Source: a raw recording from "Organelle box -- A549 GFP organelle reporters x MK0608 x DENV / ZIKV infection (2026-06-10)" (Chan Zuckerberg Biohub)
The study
Live human A549 lung adenocarcinoma cells carrying one GFP organelle marker and one mCherry virus reporter are filmed with or without dengue or Zika virus, and with MK-0608 (blocks viral genome replication) or its solvent DMSO.

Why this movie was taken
It is one of 9 fields from well 08, uninfected with DMSO, a control for the infected and drug-treated wells. Fields may overlap and are not independent replicates. Top left: GFP-TOMM20 (mitochondrial outer membrane). Top right: label-free phase, one plane. Bottom left: mCherry pAL40, a dengue infection sensor; from general knowledge, such sensors are anchored in the endoplasmic reticulum and move to the nucleus when cut by viral protease. Bottom right: merge, GFP green, mCherry magenta. Spinning-disk confocal, 0.352 µm per pixel, only 4 frames, at 0, 6, 12 and 18 h after the first; cells can move, divide or detach unseen between them. GFP is a maximum projection that may not span the whole cell depth. Fluorescence is reduced in size, with gamma 0.7 and fixed contrast; the brightest parts can saturate. Bleaching, drift and focus are uncorrected.

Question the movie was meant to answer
Without virus or drug, how do the mitochondria, the sensor's distribution and the cells look over 18 h, and does anything change?

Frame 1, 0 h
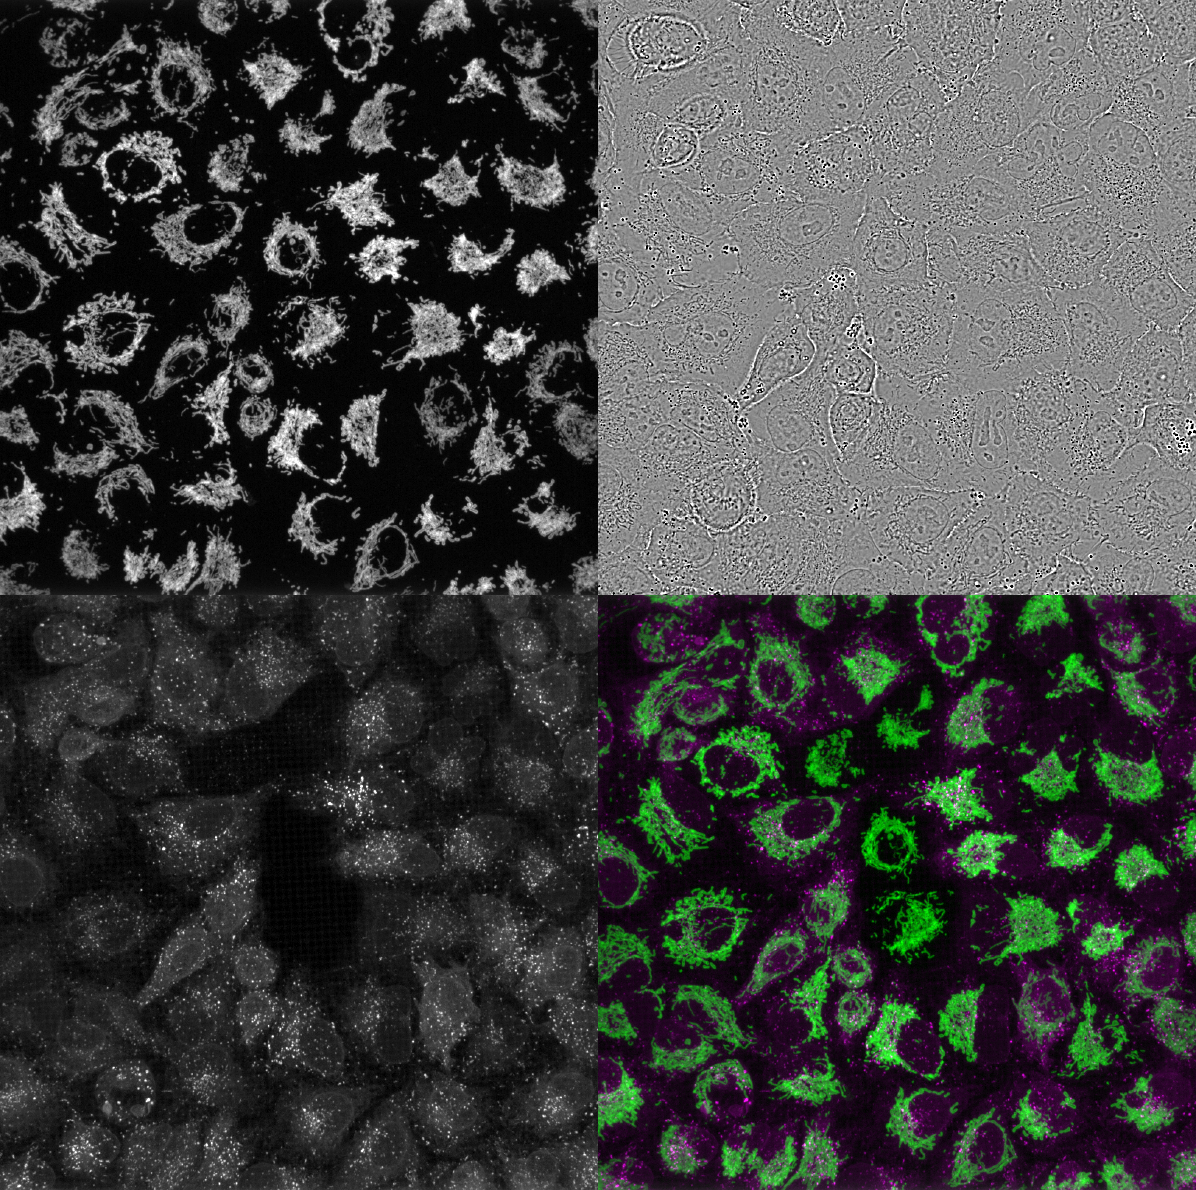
These A549 lung epithelial cells carry two reporters: GFP-TOMM20, part of the import machinery on the mitochondrial outer membrane, and an mCherry sensor for dengue protease. In sensors of this type, the fluorescent protein stays tethered to the endoplasmic reticulum until viral protease cuts it free to enter the nucleus [PMC9640912]. With neither virus nor drug here, the movie tests how far mitochondria, sensor and monolayer drift on their own over 18 h.

The cells start as a nearly confluent, mostly flat and well-spread sheet, with nuclei and nucleoli visible in phase. Their mitochondria form dense tubular networks that ring the nucleus or gather on one side of it, with shorter pieces toward the periphery. A few cells are compact or rounded. One at the lower left, about 22 µm wide, has oversized sensor blobs and a sensor-free band that coincides with a dense bar in phase. The bar could be condensed chromosomes in mitosis, but its mitochondria sit on one side, so stress is also possible.

The sensor is diffuse in most cells and draws a thin rim around many nuclei, as expected if it sits in the endoplasmic reticulum, which is continuous with the nuclear envelope. Many bright puncta cluster beside the nucleus; they are probably lysosomes, where mCherry stays fluorescent [PMC3931630], or aggregates. Some nuclei show a faint haze, but none fills with sensor, so this haze is the baseline for judging activation. A central group of about four cells has mitochondria but almost no sensor signal; it is probably a non-expressing lineage rather than a gap, and could not report infection.

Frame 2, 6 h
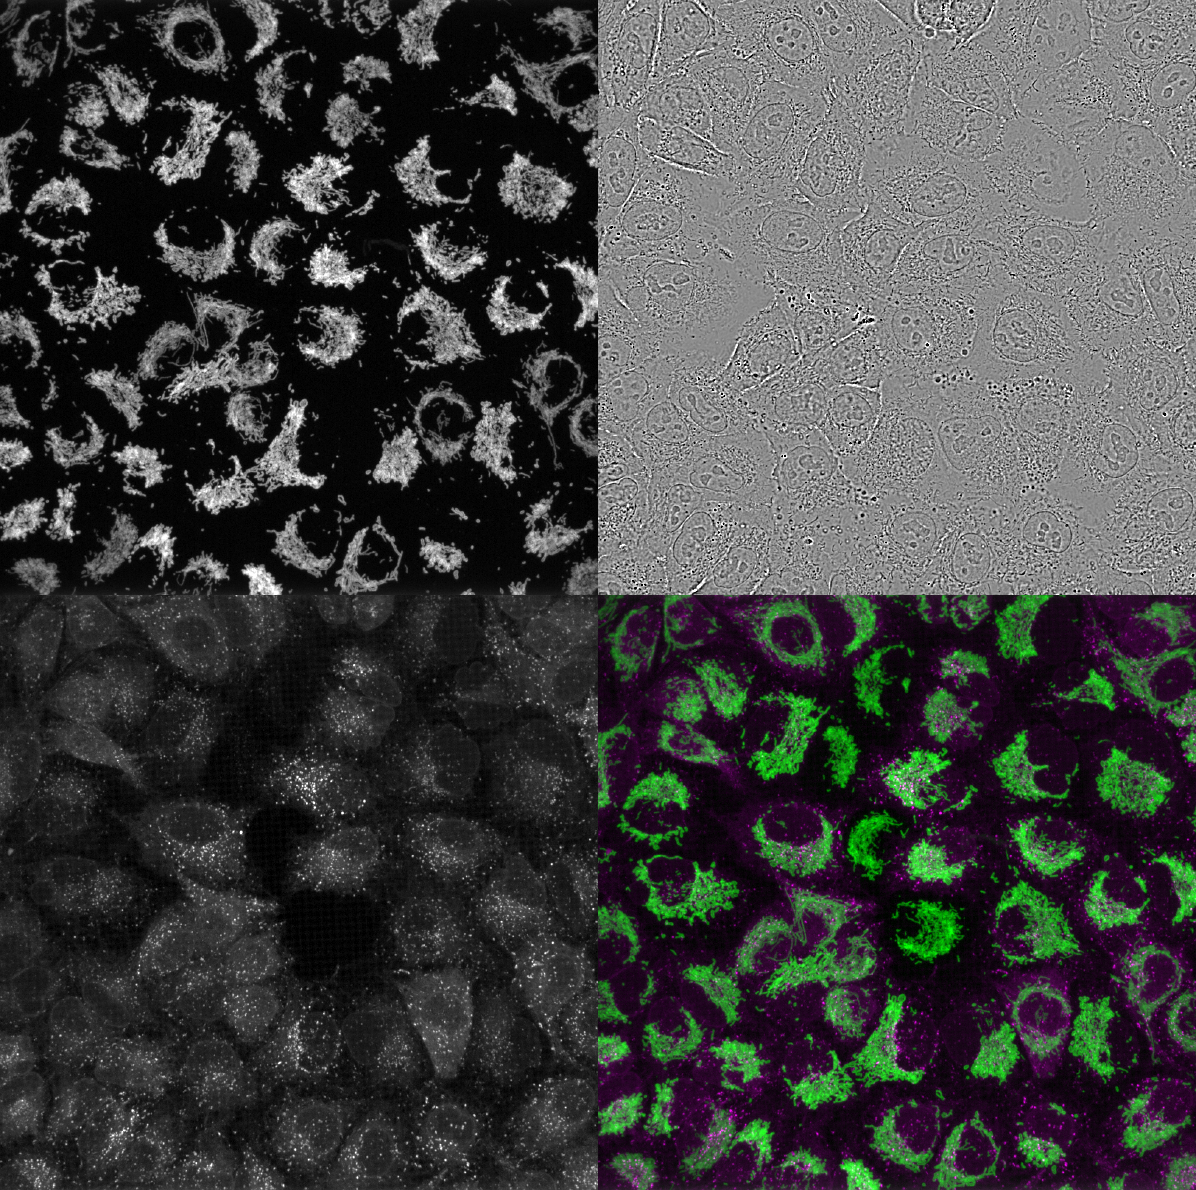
The uninfected sheet stays intact but restless: its cells migrate, respread and reposition their organelles. The narrow and small rounded cells near the centre now form a flatter, overlapping cluster, and the large rounded cell at the upper left has also given way to flat cells, which favours temporary rounding or recent division over dying. The rounded cell near the lower left is no longer recognisable; flat cells now occupy its place, so it may have spread, divided or detached. Two newly rounded cells sit side by side at the upper edge, as sisters finishing division might, although the field edge cuts through both.

TOMM20 still marks tubular networks with no general fragmentation. In several cells that can be followed, mitochondria that encircled the nucleus now form a crescent on one side, while others keep their ring. Microtubule motors and cell repolarisation probably drive this.

The sensor remains diffuse and punctate without clear nuclear accumulation, so nothing suggests cleavage. About four sensor-poor cells persist, supporting stable non-expression, but their dark territory has shrunk slightly, probably because expressing neighbours moved or spread into it.

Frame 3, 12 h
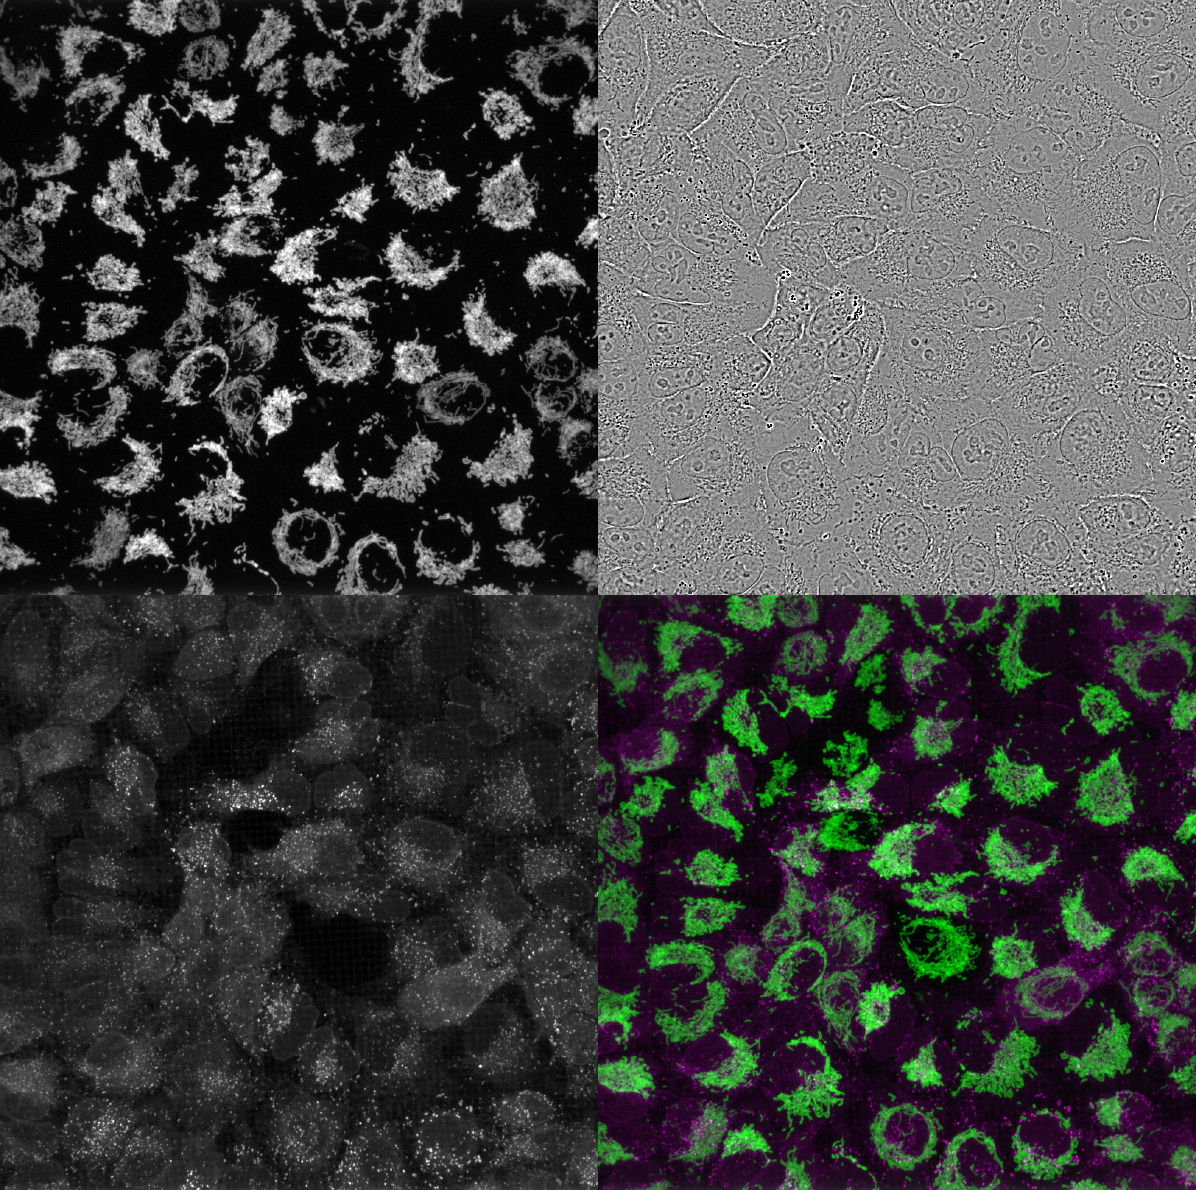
The uninfected sheet keeps rearranging, and some cells have probably divided. The most convincing pair lies near the right edge: one cell with a dim mitochondrial ring at 6 h is replaced by two smaller, equally dim rings, each around its own nucleus, with a fresh cell border between them and matching sensor levels. On the left, where one large cell spread its mitochondria at 6 h, two compact, similar-sized networks now sit face to face beside separate nuclei, also like daughters. Mitosis itself fell between frames, and migration could also bring cells together. The mirrored crescents just below are weaker evidence, since two adjacent cells already lay there at 6 h. The rounded pair at the upper edge has flattened into two neighbours with intact, sensor-rimmed nuclei.

Mitochondria also move from one-sided to surrounding: the large sensor-poor central cell and a cell near the lower edge have gone from crescents to rings around the nucleus, opposite to the changes seen by 6 h. TOMM20 still marks tubules, with no general fragmentation. The overlapping central cluster has shifted but keeps dimmer, long filaments, probably reflecting cell-to-cell differences in expression or shape.

The sensor remains diffuse and punctate without convincing nuclear accumulation. Its rims now outline several lobed or grooved nuclei, including one of the left pair, so irregular nuclei arise without virus. About six cells now lack sensor, up from about four, some as small neighbouring pairs; division of a non-expressing lineage would explain this. Their combined territory is smaller than at 6 h, mainly because the dark area around the lower cells has shrunk.

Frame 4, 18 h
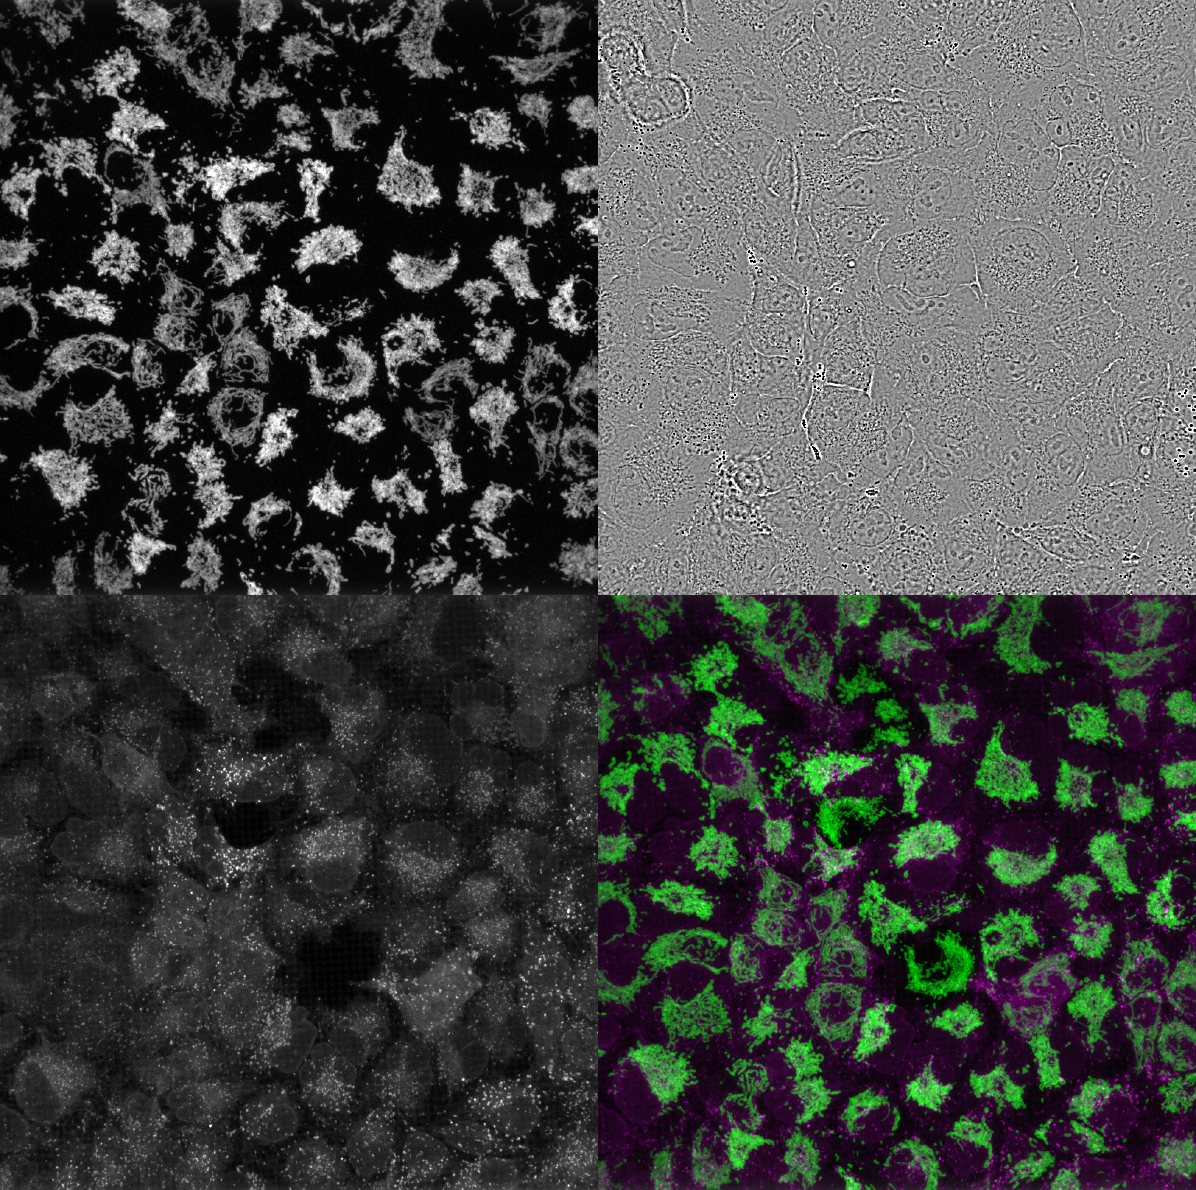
The uninfected sheet grows more crowded and keeps rearranging, without a shared mitochondrial change. Separable mitochondrial networks rise from about 74 to 87, consistent with proliferation, although cells entering the field could contribute. A possible division lies right of centre: a sensor-bright cell with long, dim mitochondria ringing its nucleus is replaced by two smaller, similarly dim networks in the same sensor-bright territory. Their matching reporter levels favour daughters, but two nuclei are not clearly resolved, so one cell with split mitochondria is not excluded. The probable daughters near the right edge remain neighbours. Along the lower edge, large rings have given way to smaller, compact networks, through division, movement or both. The face-to-face networks on the left have separated from about 16 to 20 µm, as respreading daughters might.

The large sensor-poor central cell opens its ring into a crescent again, so mitochondrial position fluctuates both ways. Short TOMM20 pieces are scattered in the upper left-centre, but across the sheet small pieces still make up about 5% of TOMM20 area, as before, and tubules persist.

Two rounded cells now sit at the upper left corner, and a granular one at the lower left; mitosis, overlap or stress could explain them. Several nuclei remain lobed. The sensor stays diffuse and punctate without convincing nuclear accumulation, giving a stable control baseline despite considerable cell movement. Expressing cells have closed in on the sensor-free territory, now roughly half its area at 0 h.

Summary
Uninfected A549 cells carry GFP-TOMM20 on their mitochondria and an mCherry dengue sensor. Sensors of this kind stay on the endoplasmic reticulum unless viral protease frees the fluorescent protein to enter the nucleus [PMC9640912]. At 0 h the nearly confluent sheet holds tubular mitochondria around or beside nuclei, and diffuse sensor with nuclear rims and puncta, probably lysosomes or aggregates. By 6 h the cells have moved, narrow or rounded central cells have joined a flatter, overlapping cluster, and a rounded pair sits at the upper edge. At 12 h a dim ring near the right edge has become two rings around two nuclei, and face-to-face networks on the left also suggest division; the large sensor-poor central cell has a mitochondrial ring. By 18 h that cell shows a crescent again, more networks fill the field, and two small, dim networks may belong to daughters of the sensor-bright cell right of centre. Two rounded cells at the upper left and a granular one at the lower left remain unexplained. Growth is likely, but no division was followed through.

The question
The movie answers the question partly. Across all four frames, mitochondria stay mostly tubular, with no collapse or fragmentation shared by the sheet; small pieces hold about 5% of TOMM20 area throughout. The sensor stays diffuse and punctate, without convincing nuclear accumulation, whereas in a dengue-infected field of the same experiment it fills many nuclei by 6 h and most by 12 h. Nothing here suggests activation. Cells do change: they move, respread, shift their mitochondria and probably divide, and separable mitochondrial networks rise from about 72 to 87, mostly between 12 and 18 h. Two other fields of this well rise similarly. Several nuclei are lobed, most plainly at 12 and 18 h, and lobed nuclei also occur in those fields, so crowding, compact networks or lobed nuclei alone do not indicate virus or drug. Frames 6 h apart cannot give rates of division or death, and uncorrected bleaching and focus prevent reading small intensity changes. Cells lacking sensor cannot report.

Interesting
1. Cells with the strongest diffuse sensor, such as the one right of centre and the central cluster, often have dimmer, longer mitochondrial filaments, but sensor-free cells have ordinary TOMM20 levels. The inverse relation is weak here, clearest at 0 and 6 h, and is absent or reversed in two other fields of the well. Clonal differences in expression or thickness therefore seem likelier than sensor load harming mitochondria. I am fairly sure the relation is not general and unsure of its cause. Single-cell measurements, MitoTracker and sensor-free clones would test it.

2. Sensor-free cells rise from about four to six by 12 h, some in small pairs, while keeping GFP, even as their territory shrinks to roughly half by 18 h. This suggests heritable loss or silencing of the sensor, or an untransduced lineage, squeezed by growing neighbours; immigration is possible. I am fairly sure of the persistence and less sure of the division. Tracking every 10 min, sorting and genomic PCR would test it.

3. The large sensor-free cell appears to switch from crescent (6 h) to ring (12 h) and back to crescent (18 h), so mitochondrial position is probably dynamic and might follow polarity. I am moderately sure, since identity is inferred across gaps. Faster imaging with Golgi or centrosome markers, and low-dose nocodazole, would test it.

